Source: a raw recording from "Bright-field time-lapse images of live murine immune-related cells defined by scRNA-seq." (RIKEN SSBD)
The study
The depositors filmed single live mouse cells in bright field, then isolated each with an automated cell picker and profiled it by single-cell RNA sequencing, which gave its type. One set covers three cell lines (T cell, leukemia, hematopoietic progenitor); another covers primary blood CD4+ T, CD8+ T and B cells.

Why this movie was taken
It is one of many recordings pairing a cell's appearance over time with its sequenced type; it was not chosen for a particular event. This cell was assigned to the leukemia line; the lines were apparently imaged as a mixture (inferred from the file name). Greyscale transmitted light, Nikon Ti2-E inverted microscope, 20x objective, one focal plane, no label; brightness is optical contrast and depends on focus. 30 frames, 1 min apart, 0 to 29 min. The field is 32 x 32 µm, enlarged 4x from 100 x 100 px (0.08 µm per pixel as shown), with fixed contrast and no frames dropped or averaged. The crop appears re-centred on the cell in each frame (inferred), so travel cannot be read. No treatment or control is recorded; medium, temperature and substrate are unknown.

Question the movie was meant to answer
What do the shape, outline and visible texture of this cell look like over 29 min, and do they change?

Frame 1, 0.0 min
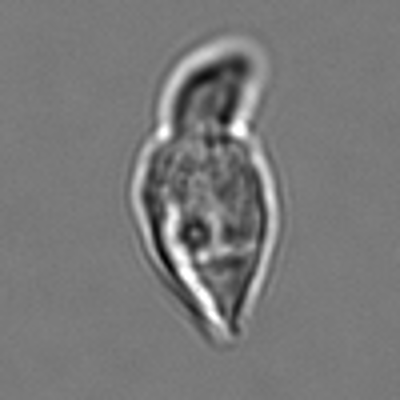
This is a single mouse leukemia-line cell, typed afterwards by RNA sequencing, and the movie asks how its shape and texture change over 29 minutes. A blood-lineage cell like this holds its shape with a thin actin-myosin cortex beneath the membrane. In other leukocytes, actin polymerization or pressure-driven blebbing pushes out a front, while myosin contraction pulls in a narrow rear, the uropod. Nothing here is labelled, so the cortex and nucleus must be inferred from optical contrast.

The cell is already strongly polarized, about 24 µm long and 11 µm wide rather than a resting sphere. One end bulges into a smooth lobe beyond a sharp neck, and the other tapers to a point. The lobe is probably a broad protrusion or large bleb, and the neck a place where the cortex constricts the cell. The point may be a uropod or an adhesion holding the rear, but one frame cannot show which end leads. A small attached cell or a late division could also give a neck, although the texture seems to run through it.

The granular body probably contains the nucleus and organelles. Near the tapered end sits a round inclusion, perhaps a vacuole or lipid droplet, beside a ridge that may be folded membrane. The continuous outline suggests an intact cell.

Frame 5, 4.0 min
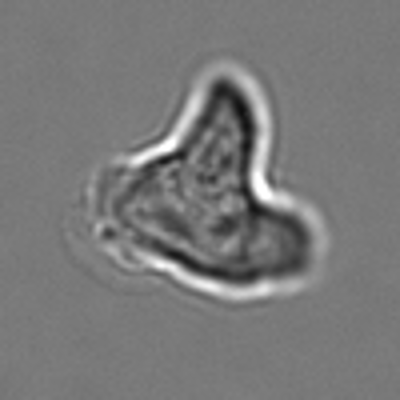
The cell is rebuilding its actin cortex minute by minute, trying out several protrusions rather than keeping one fixed axis. By 1 min a thin, faint sheet fans out around the tapered end. It looks like an actin-driven lamellipodium, and it shifts around that side of the cell, ending as a ruffled margin on one flank at 4 min. This weakens my earlier reading of the point as a uropod. The thick projection opposite persists throughout. Measured against the faint fixed background, the body shuffles only 2 to 4 µm per minute until 3 min, then moves about 7 µm directly away from that projection, which follows it. The projection is therefore probably the rear.

The neck opens, pinches again at 2 min, then widens into a cone with granular cytoplasm running through it. That argues against late division or an attached cell, and fits local, reversible myosin contraction. By 4 min a smooth, granule-poor lobe bulges from the other flank, probably a bleb or broad pseudopod, leaving the cell three-armed. The round inclusion can no longer be identified, perhaps because it moved out of focus.

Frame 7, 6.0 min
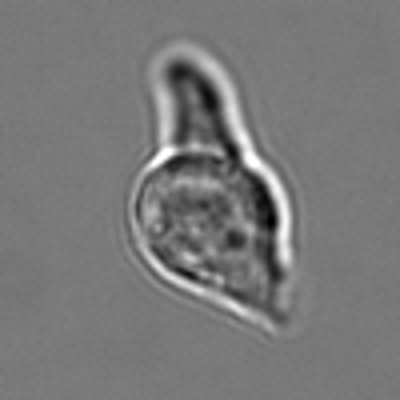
The cell commits to a single axis and runs forward along it, covering about 12 µm in two minutes with its new tapered end leading and the smooth finger trailing. The switch out of the three-armed shape takes less than a minute. The front first jumps about 10 µm ahead while the finger's tip follows by only 3 µm, and over the next minute the tip catches up by nearly 7 µm. Front protrusion followed by myosin-driven retraction of the rear would give this order. The ruffled sheet is gone by 5 min, consistent with actin protrusion stopping there while cortical tension rounds that flank. The smooth side lobe has probably extended into the point, since a dark granule lies toward that side before and after, though a one-minute gap cannot exclude the cell turning. The point is forked at 5 min and single at 6 min; because it leads, it is probably a narrow pseudopod rather than a tail.

The finger, about 8 µm long, now lacks the granules that filled the cone, and a curved border crosses its base. Contraction or the nucleus may be holding organelles back, or it may be a bleb with the old cortex left at its base. This border makes continuity across the neck less certain than I suggested.

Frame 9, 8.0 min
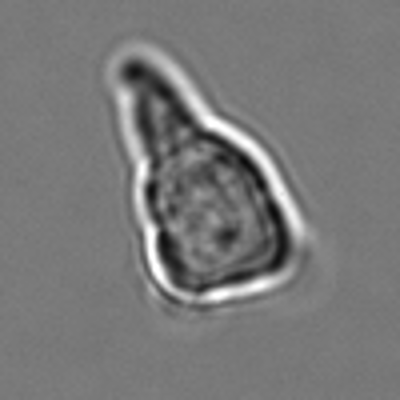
The cell pauses, pivoting about its finger while it pushes out a new actin sheet at the opposite end and swaps its pointed end for a broad, blunt one. Its centre shifts only about 3 µm in two minutes, mostly sideways, and the finger's tip stays within about 1 µm of its place. At 7 min a thin, faint, ruffled fringe lies along the base of the point. By 8 min the point is gone, the end is nearly flat, and only a faint skirt shows beyond its two corners. This is probably a lamellipodium that the cell body then filled. The finger keeps its length of about 8 µm but tapers. Having trailed during the run, and now holding still while the body swings, it behaves like a uropod that is anchored or simply slow to follow.

The border at the finger's base breaks up and fine texture appears inside, favouring continuous cytoplasm over a sealed-off bleb. The granular region in the body is now a clearer oval with a smooth edge, possibly the nucleus. The dark spot, held in nearly the same place within it, could then be a nucleolus rather than a granule.

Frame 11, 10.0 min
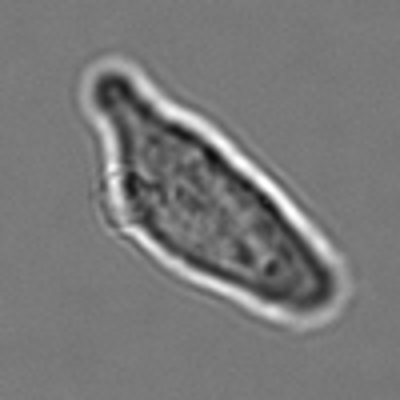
The cell blows out a large, pale blister from its flank and draws most of it back within about two minutes, while its body stretches into a spindle. The blister, about 6 by 7 µm and absent at 8 min, stands out at 9 min with a thin, smooth edge and few granules. By 10 min only a small rim remains beside dark folds in the body. This fits a bleb: pressure pushes membrane off weakened cortex, cytosol fills it, then new actin and myosin haul it in. Blebs in other cells typically swell in 10 to 30 s and retract over 1 to 2 min (PMC4632591), which matches this timing. A brief flat lamella is the alternative. Its recovery argues against cell death.

The cell as a whole hardly travels, its centre moving less than 2 µm. Between 9 and 10 min the front alone advances about 4 µm, first as a blunt lobe that then narrows, taking cell length from about 20 to 26 µm. The finger's tip stays put while granular cytoplasm fills its base and leaves only a knob, so the finger disappears mainly by refilling rather than by being pulled in. The oval border is lost. The dark spot is still clear at 9 min, but two similar spots lie near the front at 10 min, so my nucleus and nucleolus readings are less secure.

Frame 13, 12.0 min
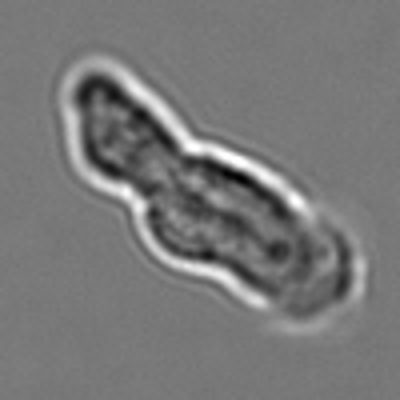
The cell sets off in a fast run, covering about 15 µm in two minutes along its long axis while its waist tightens and a new protrusion extends ahead. The second minute alone carries it about 9 µm, and its rear tip travels about 13 µm in all, so the whole cell moves rather than just stretching. At 11 min a shallow waist appears and the front carries only a faint fringe. By 12 min the waist has narrowed from about 6 to 5 µm, and a pale, granule-poor cap extends several micrometres beyond the darker body. Actin probably drives the cap, perhaps helped by cytosol pressed forward as cortical myosin contracts. A bleb is possible, but its early fringe favours a lamellipodium.

The flank that blebbed becomes a rounded, granular shoulder at 11 min with the knob still beside it; by 12 min both have merged into a broad lobe. This lobe trails the run, so it is the rear, broadened by cytoplasm instead of drawn out into a finger. Texture crosses the waist, and earlier necks reopened, so a contractile ring of a migrating cell fits better than division. The dark streak ending in a spot may be a folded nucleus or a surface crease.

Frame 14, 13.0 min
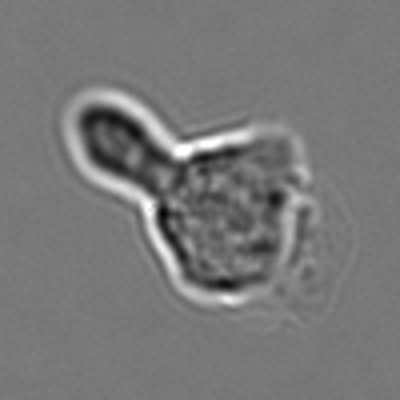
The cell draws up its rear while spreading its front into a thin actin sheet and broadening its body behind it. Its rear tip comes forward by nearly 5 µm but its leading edge stays almost where it was, so the cell shortens from about 28 to 23 µm and the broad rear lobe narrows again to a smooth finger. A very faint fan with a fine, uneven edge now reaches about 5 µm beyond the granular body, where the cap stood at 12 min. Such thinness fits a lamellipodium and weakens the bleb alternative for the cap. One front corner still carries a thicker, granule-poor lobe, so the front is not uniform.

The body widens to roughly 12 µm as the rear lobe shrinks. Cortical myosin probably squeezed cytoplasm forward through the waist; in neutrophils, RhoA-driven myosin contraction retracts the uropod (PMC3808352), and a trailing pole that retracts after a run fits that role. Because the waist separates two very unequal parts, division looks even less likely.

The long streak disperses into fine, granular texture with separate dark spots near the front margin, favouring a transient surface crease over a lasting nuclear fold, although flattening or rotation could also change it.

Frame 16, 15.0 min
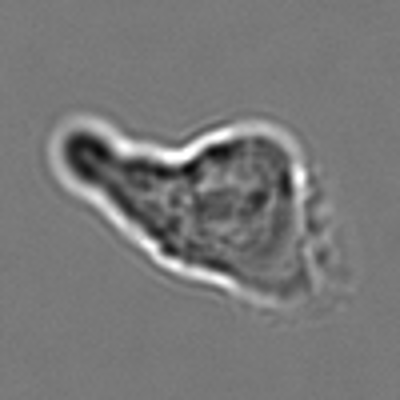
The cell briefly splits its leading side into two competing fronts, then restores a single broad one, and makes no headway meanwhile. Its centre shifts less than 3 µm in two minutes, mostly sideways. At 14 min the fan has given way to two blunt arms, each ending in a faint, thin sheet, with a straight edge about 5 µm long between them. Actin probably kept polymerizing at both corners while contractile cortex held the stretch between. By 15 min one corner is rounded and smooth, the other still tapers, and a short, ruffled fringe runs along the front. The cell may have withdrawn one arm or filled the gap; its axis also turns by about 10 degrees, which could contribute.

The opposite end keeps its place to within about 1 µm, so the front reorganizes around a stationary uropod-like rear. Its finger first narrows, then granular cytoplasm occupies a wide cone at its base, leaving only a smooth knob. This again shows the neck is reversible and argues against division.

A rounded area with dark spots appears in the body, possibly the nucleus, but it has not been traceable between frames.

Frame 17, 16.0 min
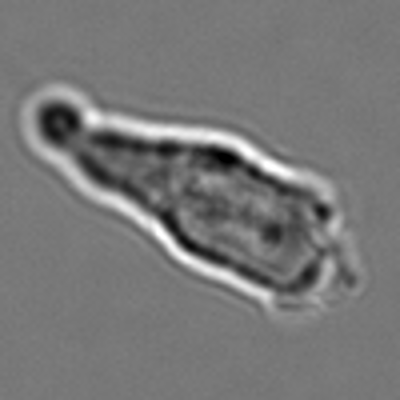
The cell draws its flanks in and stretches into a slim wedge, going from about 22 to 26 µm long and from about 12 to 9 µm wide. The stretch comes from the front, which moves several micrometres ahead while the rear tip follows by less than 2 µm. The rounded front shoulder and the concave flank behind it both flatten into nearly straight sides. Cortical myosin probably squeezes the flanks while the front pulls against a rear that lags or still adheres, though a slight roll of the cell could also narrow its profile.

The ruffled front breaks into a short skirt at one corner and a thin spike about 3 µm long beside a notch. Actin protrusion therefore seems to be local, or the spike could be a sheet folding or retracting. The knob rounds into a ball about 3 µm across on a pinched neck, consistent with a uropod tip. A very faint strand runs backward from the ball, only just above the background; it may be a membrane tether or retraction fibre, which would help explain the lagging rear.

A grainy oval with a dark spot toward the front keeps a similar layout across both frames, modestly strengthening the nucleus and nucleolus reading. Its stretched outline suggests it is deforming with the cell.

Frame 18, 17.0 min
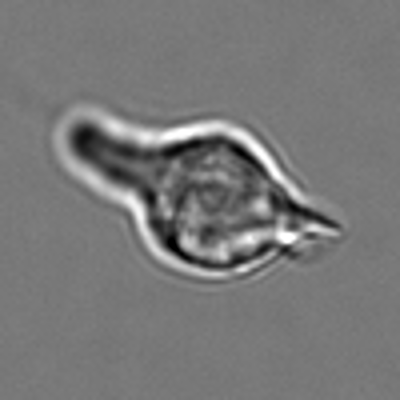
The cell gives up its stretch by withdrawing its front, and the wedge gathers into a round, granular body about 11 µm across. From tip to tip it shortens from about 29 µm, front spike included, to 23 µm. Most of this is the front retreating by about 5 µm, while the rear tip comes forward by only 1 to 2 µm, so loss of front adhesion explains the recoil better than release of the rear. The broad front collapses into a tapered point about 5 µm long, with only a scrap of faint sheet beside it. Actin protrusion there has probably stalled while myosin-driven cortical tension rounds the body; the strong contrast at the point's base may be membrane folding as the front withdraws.

At the opposite end, the pinched ball and wide cone become one smooth finger about 7 µm long, its granules apparently drawn into the body, and the faint strand behind it is still visible. This nearly repeats the shape at 6 min, when the cell was running rather than recoiling, so the gathered shape does not by itself show whether the cell is advancing.

The grainy oval is replaced by curved, ring-like texture, with a dark spot now near one flank. A rounding or rolling nucleus could explain this, but the nucleolus reading weakens again.

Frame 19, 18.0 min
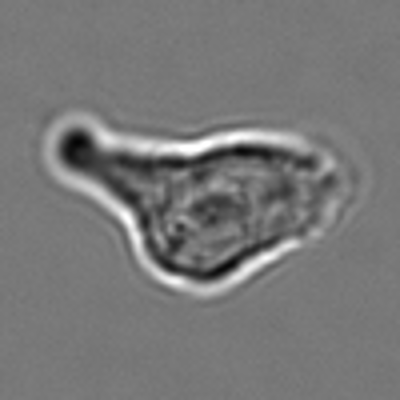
The cell reopens its front within a minute, replacing the tapered point with a blunt leading side about 7 µm wide. Granular cytoplasm now runs almost to its ragged margin, where the thick, high-contrast outline of the flanks fades, suggesting that the cell thins there. Renewed actin polymerization probably spreads this edge, with myosin-driven pressure helping to fill it. The strong contrast at the point's base disappears, consistent with a membrane fold opening out. The point-to-blunt switch resembles that of 6 to 8 min, supporting repeated gathering and spreading.

Total length stays near 23 µm and the cell's centre moves less than 2 µm, so the cell mainly redistributes its contents without advancing, as it did from 6 to 8 min. At the opposite end the finger again becomes a small ball on a widening cone, with texture entering its base; its tip moves only about 1 µm. This further supports a persistent uropod-like rear with reversible contents.

A darker oval with small spots lies in mid-body, with curved lines beside it toward the rear. It may be the nucleus, but the previous ring-like texture cannot be matched to it confidently.

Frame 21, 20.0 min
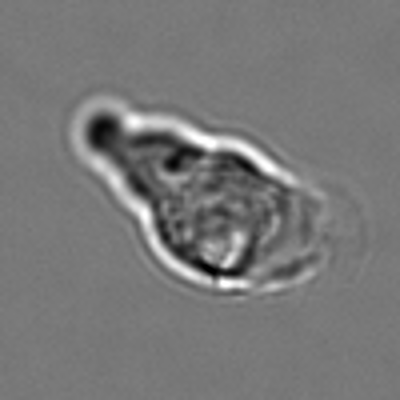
The cell flattens its front half into a broad, ragged disc, then replaces it within a minute with a smoother, layered actin sheet. At 19 min its high-contrast outline is lost around the leading half, and fine granular texture spreads through a body about 12 µm across. Actin protrusion has probably thinned this margin against the substrate. By 20 min the granular body has drawn back and rounded, leaving a pale, granule-poor zone ahead of it and a still fainter fan beyond. This fits a lamellipodium from which organelles are excluded, though the faintest arc may be partly an optical fringe.

The rear keeps its 3 µm ball throughout while the cell's axis swings, further supporting a uropod-like pole. A curved border crosses the cone's base at 19 min and largely opens by 20 min, consistent with transient contraction or a nuclear edge. New dark and bright streaks near opposite flanks are probably folds formed as the body gathers. The mid-body oval is lost, leaving the nucleus unresolved.

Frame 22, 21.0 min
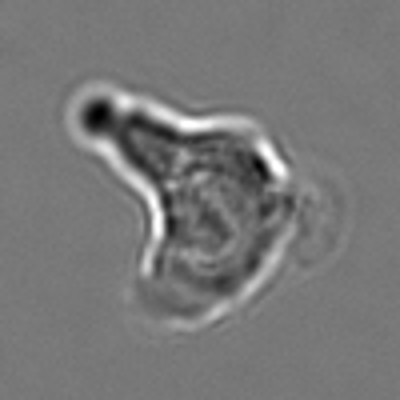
The cell turns its leading side, letting the old front stall while a new lobe pushes out from one flank. The layered pale zone ahead of the body is gone, and beyond a now sharper body edge only a very thin fan remains, about 8 µm wide and 4 µm deep. Its outer edge is still where it was a minute ago, so this front has stopped advancing. Around the corner, a smooth, granule-poor lobe about 8 µm wide bulges where the flank was rounded a minute ago, and the cell's centre moves about 3 µm, turning toward the lobe's side. Its outline fades at one corner, suggesting a thin, probably actin-driven margin, though a bleb is possible. The flank between lobe and rear becomes concave, probably because contractile cortex holds it while the front spreads sideways.

The 3 µm ball and its cone stay at the rear and follow by about 2 µm, so front activity shifts around a stable uropod-like pole. The strong streaks near both flanks disappear, supporting transient folds that open as the body spreads. Curved lines now surround a dark patch in mid-body, perhaps the nucleus, but it cannot be matched to earlier ovals.

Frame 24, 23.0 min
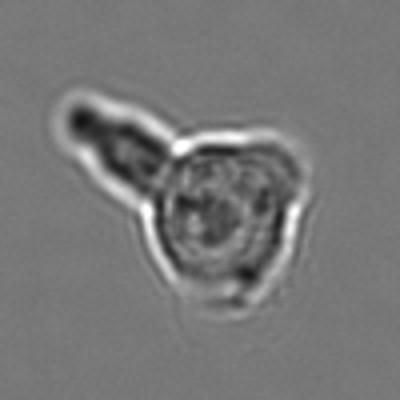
The cell spreads the lobe's side of its front into a thin, ragged sheet by 22 min, then gathers in and clamps the base of its rear by 23 min. The granule-poor lobe loses its firm outline and joins a rough margin that runs round toward the fading old front, while the shoulder beyond that keeps its firm edge. This favours an actin-driven lamellipodium over the bleb I allowed. A minute later the body is round, about 11 µm across, with only a short lip left there and a smooth bulge at the neighbouring corner, possibly the next protrusion. Over these two minutes the cell advances about 4 µm and its rear keeps pace, a slow walk compared with its earlier runs.

A notch forms first on one side of the cone; a second then appears opposite, narrowing the neck from about 7 to 5 µm. Cortical myosin probably tightens here, and a pale border crosses the resulting thick finger. Texture remains inside it, and earlier necks reopened, so division is still unlikely.

The mid-body dark patch with a curved line persists in all three frames, modestly strengthening the nucleus reading, although its changing shape and optical fringes leave it uncertain.

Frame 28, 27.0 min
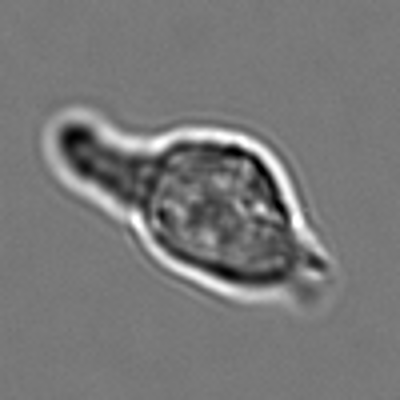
The cell sets off again, travelling about 15 µm from 23 to 27 min while its front moves round the leading side and settles opposite the rear. It starts slowly, with less than 1 µm in the first minute. The front then stretches about 7 µm ahead as the rear follows by 2 to 3 µm, and in the last minute the whole cell moves about 8 µm. By 24 min the clamped neck has reopened into a granular cone, supporting reversible myosin contraction over division. A pale, thin-edged lobe about 5 µm wide bulges beside a sharp notch, and is gone a minute later. It is probably a bleb, though a brief lamella would look similar.

A faint fan appears on the leading side at 24 min. A ragged, spiky fringe follows at 25 min, including the corner I flagged as the next protrusion, and by 26 min one thin sheet reaches about 5 µm ahead. These probably reflect shifting actin assembly. By 27 min the sheet has shrunk to a two-pronged scrap and the body is a firm-edged oval, as cortical tension probably rounds it even though the cell has just run forward.

The rear pole trails throughout, its ball thickening into a blunt finger. A faint strand runs back from it at 25 and 26 min, probably a tether or retraction fibre. A haloed dark spot near its base at 24 and 25 min, perhaps a vesicle, cannot be followed further; the mid-body patch also becomes indistinct, leaving the nucleus unresolved.

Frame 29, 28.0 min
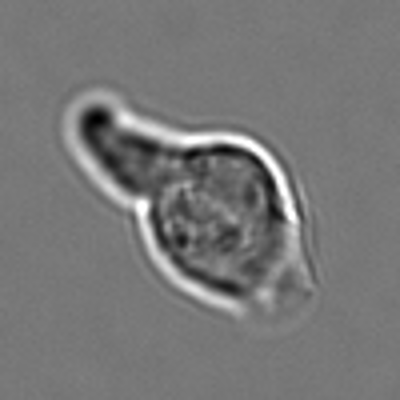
The cell reopens its front within a minute, turning the two-pronged scrap into a thin fan about 8 µm wide at its base and reaching roughly 4 µm ahead of the granular body. The firm outline fades across this stretch while both flanks keep theirs, which fits renewed actin polymerization spreading a lamellipodium from which organelles are largely excluded. A bright streak at the neighbouring body edge disappears, probably a membrane fold opening as the front spreads.

After its run the cell halts: its centre does not move measurably, and the fan fills the space beside the scrap without passing its tip by much. The rear tip draws up about 3 µm, so total length falls slightly, to about 24 µm, and the cell mainly redistributes its contents. The finger widens at its base into a cone with a narrow tip. The curved border that crossed it gives way along one flank, where texture now runs into the body, while a sharp notch remains opposite. The cortex has probably relaxed on one side only, again arguing against division.

A dark spot about 1 µm across lies near the notched flank; it may be the spot seen there a minute ago, but its identity is uncertain and the nucleus remains unresolved.

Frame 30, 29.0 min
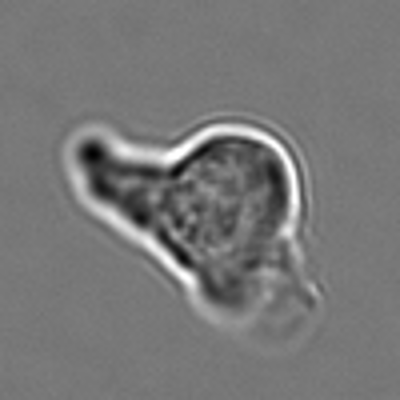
The cell drives its front further out while relaxing one side of its rear neck, and moves forward again by about 5 µm with its rear tip keeping pace, so it ends the recording polarized and migrating. The thin fan now reaches about 6 µm beyond the granular body, with a fine crease along one edge, probably a small ruffle. Beside it, a thicker, darker lobe bulges where the flank was firm a minute ago. Continued actin polymerization probably extends the sheet, while cytoplasm fills the lobe; a bleb cannot be excluded there.

At the rear, the notch opens into a nearly straight flank while the opposite side bends in more sharply. Texture crosses the broad base, so cortical contraction has probably shifted sides, and division again looks unlikely. The 1 µm dark spot cannot be followed among several spots now near this base, and the nucleus remains unresolved.

The cell's shape and visible texture have thus changed within single minutes around a recurring narrow pole. From 1 to 29 min the cell travels about 64 µm net, roughly 2 µm per minute, in bursts and pauses with that pole trailing, which makes it a true rear and very probably a uropod.

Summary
This mouse leukemia cell stays polarized for 29 min and migrates in bursts while remodelling its outline from minute to minute. A thin, probably actin-driven front repeatedly spreads and withdraws, while myosin-driven cortical tension probably gathers the body and pinches a narrow, uropod-like pole that trails. The crop follows the cell, but a faint fixed background gives its travel: about 64 µm net from 1 to 29 min.

The cell starts about 24 µm long, with a lobe beyond a neck at 0 min. It becomes three-armed at 4 min and settles on one axis by 6 min, running about 19 µm from 3 to 6 min. It then pauses; a probable bleb leaves its flank at 9 min and is mostly withdrawn by 10 min. From 10 to 12 min it runs about 15 µm as cytoplasm broadens the rear and a waist tightens; by 13 min the rear is drawn up and the front is a thin fan. It stretches to 26 µm at 16 min, or 29 µm with its front spike, then withdraws the front and shortens to 23 µm. From 16 to 20 min it moves only 2 µm, spreading and gathering in place. It runs again, about 16 µm, from 24 to 27 min and ends advancing with a fan about 6 µm long. Necks reopen each time and no division occurs.

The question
The cell is elongated or wedge-shaped, with a granular body, a narrow rear and a changing front, and all three features change strongly. The outline is a spindle at 10 min, a slim wedge at 16 min, has a sideways lobe at 21 min and is round-bodied with a fan at 29 min. Firm edges fade where the front thins. Granules fill the body but are sparse in thin protrusions. One dark spot in the forward part of the body is seen in most frames up to 12 min, with a similar one at 15 and 16 min; other spots and curved lines rarely last.

The movie answers clearly for shape and outline. It answers only partly for texture, because one focal plane cannot separate organelle movement from rolling or defocus. One cell cannot define its type: of three other leukemia-line recordings, two show mostly rounded cells and one a similarly polarized, travelling cell.

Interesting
1. The narrow pole trails while the front moves around the leading side, notably from 19 to 29 min. A stable uropod could organize polarity; in T cells, losing a stable uropod brings blebbing and frequent turning (PMC2808253). I am confident that this pole is the rear, but less sure that it sets polarity. A faint strand behind it in several frames, clearest at 16, 25 and 26 min, suggests a tether or retraction fibre. Labelled membrane, myosin and ezrin, with gentle cutting of the strand, would test whether it restrains the rear.

2. A flank blister about 6 by 7 µm appears and largely recovers within two minutes, between thin-sheet protrusions. The cell may use both blebs and lamellipodia. Confidence is moderate, because a brief lamella could look similar. Imaging membrane and F-actin every few seconds should show whether membrane detaches before actin returns; blebbistatin and Arp2/3 inhibition would separate the drivers.

3. The cell alternates runs with pauses, and gathers its shape at about 6, 17, 23 and 27 min. Gathering ends a run at 6 and 27 min but is a recoil in place at 17 min, so shape alone does not report speed. Alternating actin protrusion and RhoA-driven contraction could produce both. Confidence in bursts is good; confidence in a regular rhythm is low. Longer recordings of many cells with a RhoA biosensor, with and without ROCK inhibition, would test this.

